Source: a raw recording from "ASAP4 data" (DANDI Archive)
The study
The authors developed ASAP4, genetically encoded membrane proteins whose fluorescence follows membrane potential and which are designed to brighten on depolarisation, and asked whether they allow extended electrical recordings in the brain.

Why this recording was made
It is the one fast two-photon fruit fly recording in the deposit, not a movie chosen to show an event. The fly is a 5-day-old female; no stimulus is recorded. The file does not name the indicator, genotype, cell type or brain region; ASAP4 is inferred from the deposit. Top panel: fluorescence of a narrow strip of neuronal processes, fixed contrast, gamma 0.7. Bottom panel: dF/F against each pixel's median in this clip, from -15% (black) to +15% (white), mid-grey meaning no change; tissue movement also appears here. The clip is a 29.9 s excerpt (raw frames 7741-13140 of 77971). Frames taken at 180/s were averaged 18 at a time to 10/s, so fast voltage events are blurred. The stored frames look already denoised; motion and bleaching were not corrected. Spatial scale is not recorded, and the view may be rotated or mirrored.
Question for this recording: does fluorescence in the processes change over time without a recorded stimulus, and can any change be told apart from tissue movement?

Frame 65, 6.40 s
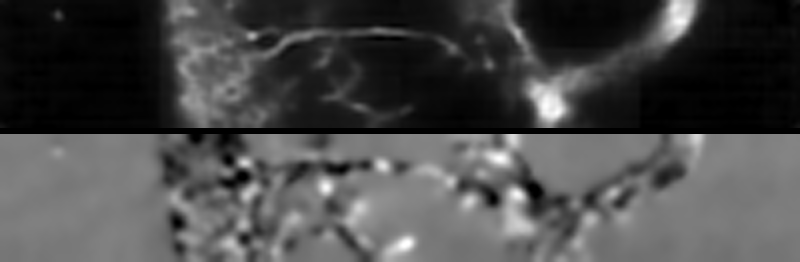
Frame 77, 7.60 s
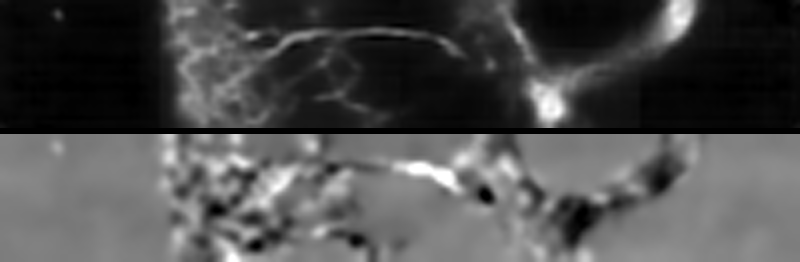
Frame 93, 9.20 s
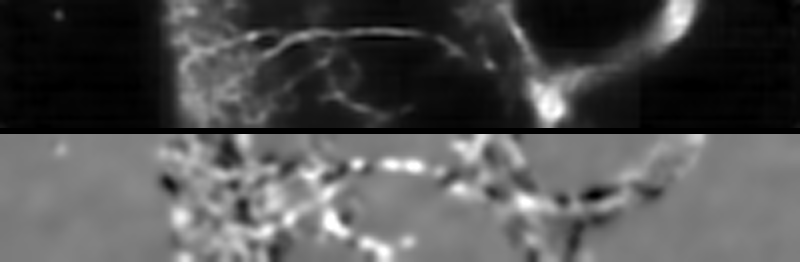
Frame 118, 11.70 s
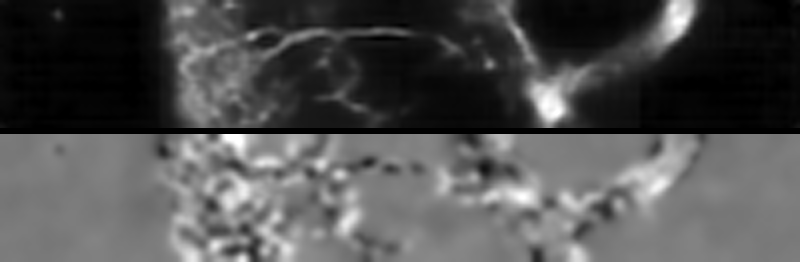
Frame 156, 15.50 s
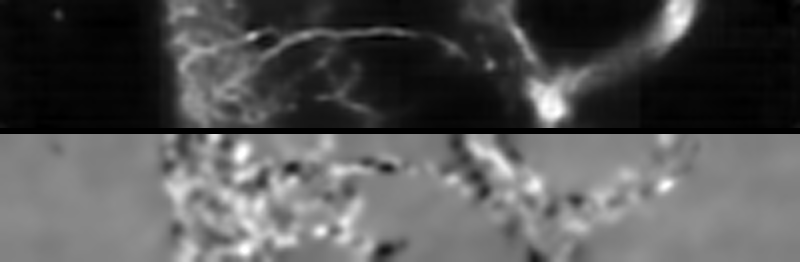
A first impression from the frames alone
The dimming crosses the arbor in the same order each time, at onset and at recovery. Seen: the upper arbor falls and recovers about 0.4 s before the lower in all three events, and the side branch is late in the second and third. Established: passive spread in a small cell takes milliseconds, so one passive unit should not show this lag. Inference: several cells or differently driven branches in sequence, a slow extracellular or glial process, or a shadow or tilt crossing the tissue. The repeated direction constrains all of these.

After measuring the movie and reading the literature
Upper branches dim before lower ones, three times
In one fly brain recording, a patch of fine nerve branches dimmed by about a tenth three times, roughly 10.7 seconds apart, and in all three the upper branches reached half-dimming and half-recovery a few tenths of a second before the lower ones, but the cause is untested and the exact delay weakens when possible focus changes are corrected.

The tests that could decide the cause cannot be run here: there is no voltage-insensitive label, second colour, stimulus log, cell identity, raw 180/s data or second movie. One test that could be run weakens the claim. When shift and focus are fitted frame by frame, the upper-to-lower lag keeps its sign in 6 of 6 transitions but exceeds that noisier method's null in only 2.

What is seen is this. Three times in 30 s the finely branched arbor and its arching neurite lose about a tenth of their brightness for around a second, then recover. Between events the arbor never falls below -0.9%. More than nine tenths of arbor pixels dim; the bright trunk nearby changes by -3.4, +0.3 and -1.2%, although a right-hand strand dims 3-5%. Lateral position shows no event-locked step.

In 3 of 3 events the upper arbor reaches half-dimming before the lower by 6.7, 2.8 and 3.8 frames, and half-recovery by 2.3, 3.5 and 3.3. Simultaneous dips added to quiet stretches, with fast or slow ramps, never gave half-depth lags as large as the six measured by the same crossing method. The order is therefore not noise at half depth. At 25% depth event 2 has no onset lag.

The rest of the order is looser. The side branch starts after the lower arbor clearly in event 2 and weakly in event 3, and does not clearly recover later. The arch starts later than the upper arbor but recovers with it or before it. Onset has a rightward component that recovery lacks, and finer spatial modes do not repeat. 'Same order each time' holds for upper versus lower only.

Averaging to 10/s cannot create lags of several frames. Denoising seams exist, but the onset gradient continues inside each band. The clip is 7% of the recording, so the repetition may not hold throughout.

Passive spread takes milliseconds (established), and so do ASAP4e kinetics. If the signal is electrical, one passive unit is a poor account, and I favour several cells or branches changing in sequence (inference, about 50%). Axial tilt, a slow ionic or glial process, and a moving shadow remain. Intervals of 106.2 and 107.3 frames also suit an unlogged stimulus clock. The record names no indicator, so even the sign of a voltage change is inferred.

The source paper could not be read. The nearest opened work reports 0.2-1 Hz states in fly sleep neurons (PMC13724273), without this sequence in the passages read. The sequence is a measured lead with an open cause.

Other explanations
1. Unrecorded periodic stimulus sweeping a sensory map (about 20%, part of the 50%). For: intervals 106.2 and 107.3 frames. Against: nothing direct; two intervals cannot separate a trial clock from a rhythm.
2. Slow ionic, pH or glial process spreading across neuropil (about 20%, inferred). For: near-smooth onset gradient, hundreds of ms. Against: the adjacent trunk is nearly spared; no direct test.
3. Axial movement or tilt (about 18%). For: fine detail falls slightly more (-13 to -14%) than coarse (-9 to -11%); frame correlation drops at events 2 and 3 and right-side fitted gain correlates with x shift (r -0.56); focus-corrected lags are weak. Against: the mean loss remains about -10% with shift and focus terms; the focus term is at most 0.93 SD from quiet in any band and event.
4. Moving shadow (about 8%). For: multiplicative loss (slope -0.09 to -0.14). Against: the trunk is nearly spared, and onset has a rightward component (0.06-0.11 frames/px) that recovery lacks.
5. Denoising or other artefact (about 4%): row seams at 11/12 and 18/19, but the onset gradient continues inside all three bands, recovery in two of three.
6. One passive unit: disfavoured by the lag if the lag is electrical.
Spared is relative: trunk -3.4, +0.3, -1.2%; right strand -4.9, -3.4, -2.8%.

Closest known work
Nearest opened: PMC13724273 (passages). Fly sleep-control dFB neurons show UP/DOWN voltage states and 0.2-1 Hz dendritic calcium transients, antiphase between hemispheres. Same: slow alternating states in fly arbors. Differs: faster, and no upper-to-lower sequence within an arbor in the passages read. What is left as new is only that coarse sequence at about 10.7 s intervals, in unidentified cells.
PMC5584994 (passages): two-photon ASAP2s/ASAP2f, with fly L2 responses to 300 ms flashes. Same method; known stimulus, no slow sequence. Its slice data give an action-potential peak delay of 1.1 ms at about 150 µm; the scale here is unknown.
PMC8637050 (passages): RhoVR-Halo in flies, evoked changes.
PMC13082015 (passages): ASAP4e kinetics.
PMC8039321 (passages): review noting R5 slow waves.
PMC13577304 (searched, no match). Raccuglia et al. 2019 and 2025 seen only in a reference list.

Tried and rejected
Chance lag: rejected at half depth for 6 of 6 transitions against fast- and slow-ramp nulls. Lateral movement: no event-locked step. Whole-field lamp change: trunk nearly unchanged. Focus change: not rejected for the lag, since only 2 of 6 corrected lags exceed their null. Single horizontal step map: poorer than a plane for onset. Stable second spatial mode: not found.
AVERAGING, PROJECTION, EXCERPT: there is no projection. Averaging 18 frames gives 0.1 s bins shared by all rows, so it cannot itself produce lags of several frames. Denoising could reshape the fine delay map. The excerpt is 5400 of 77971 raw frames (7%), so period and repeatability could be particular to this window.
A check partly failed on an unsupported argument and was replaced. Two late searches (visual stimuli; ten-second rhythms) were refused for quota, so those literatures are unsearched.

